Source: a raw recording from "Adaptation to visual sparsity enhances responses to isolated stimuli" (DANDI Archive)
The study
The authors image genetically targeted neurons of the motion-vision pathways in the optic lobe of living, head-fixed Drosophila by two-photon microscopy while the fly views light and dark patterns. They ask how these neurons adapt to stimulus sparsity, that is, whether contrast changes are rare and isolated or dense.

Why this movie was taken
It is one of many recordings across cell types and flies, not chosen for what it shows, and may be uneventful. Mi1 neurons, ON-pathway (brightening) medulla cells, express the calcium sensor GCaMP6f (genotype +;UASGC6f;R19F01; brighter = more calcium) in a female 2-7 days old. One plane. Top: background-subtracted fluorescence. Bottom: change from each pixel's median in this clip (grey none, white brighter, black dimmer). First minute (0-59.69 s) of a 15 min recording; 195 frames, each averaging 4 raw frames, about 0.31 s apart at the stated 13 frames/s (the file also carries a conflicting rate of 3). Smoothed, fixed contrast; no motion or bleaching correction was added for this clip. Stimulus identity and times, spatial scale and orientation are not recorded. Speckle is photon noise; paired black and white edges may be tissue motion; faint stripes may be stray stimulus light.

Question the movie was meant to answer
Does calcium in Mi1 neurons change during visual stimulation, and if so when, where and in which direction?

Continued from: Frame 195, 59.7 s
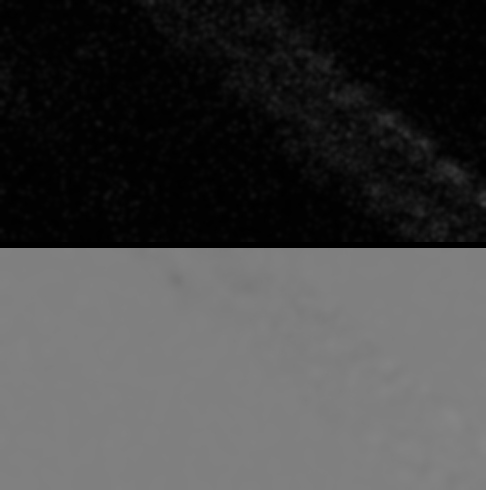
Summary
Mi1 cells, one per visual column, carry brightening signals through the medulla. From other work, brightening lifts glutamate inhibition from L1, with GABA receptors also involved (PMC6845231), so Mi1 depolarises and calcium enters. Here calcium was at rest until about 4 s, then rose seven times, about 2 s apart, until about 18 s. These rises were nearly synchronous across the middle and near-end columns. Slower responses followed near 26, 40, 47 and 56 s, with rest between them, and a strand and a bead at the far end lit up alone from 22.2 to about 23 s.

The slower responses moved between columns: toward the far columns near 26 and 47 s, toward the near end near 40 s after a weak rise passing the other way, and first outward, then back, from 55.1 to 57.5 s. In each, the signal then fell by roughly half per 0.3 s frame, ending at rest.

Noise outside the tissue, probably stray stimulus light, jumped for about 1.1 s with each of the seven responses and rose weakly for about 5 to 6 s around each slower one. Full-field flashes followed by moving bright shapes would explain both.

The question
Yes, with one caution: stimulus times come only from stray light. Mi1 calcium rises with light. During the flashes it follows stray light by about one frame, starts to fall before the light ends and falls faster in the dark. Another fly's Mi1 cells behave the same at almost the same times, whereas in an L3 recording, with similar flash times, calcium runs in antiphase. Frames at 25.2, 39.7 and 55.1 s show local starts, while 0.0 and 59.7 s show the quiet state. Rises include margin beads, crossing fibres and both margins; far columns respond weakly. Between responses calcium sits at one resting level, so no decrease was resolved, though GCaMP6f's low resting signal would hide a small one. An effect of sparsity cannot be tested here, because flashes and moving shapes differ in more than density.

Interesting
1. The seven flash responses kept the same peak within about 7%, judged from the parts of the band that did not saturate, and the slower ones were similar or slightly larger. Widths at half height were 1.0 to 1.2 s for flashes and about 1.4 to 1.7 s for the others, which may simply follow how long each column was lit. Confidence is high that peaks did not decline, low on any adaptation by sparsity. Test with identical brightening steps at different intervals.

2. Activity travelled in both directions and stopped before the far columns, while stray light usually outlasted the calcium. Bright shapes leaving the columns' view would explain this; weaker far-column input or expression could add to it. Confidence is high in the differing order, moderate in the cause. Test by mapping receptive fields, then presenting edges in both directions across all columns.

3. The far-end rise at 22.2 s came without a change in stray light and decayed in place, so it may be spontaneous or very local input to one or two columns. Confidence is high that signal rose, low in the cause. Test by looking for repeats in darkness and during repeated identical stimuli.

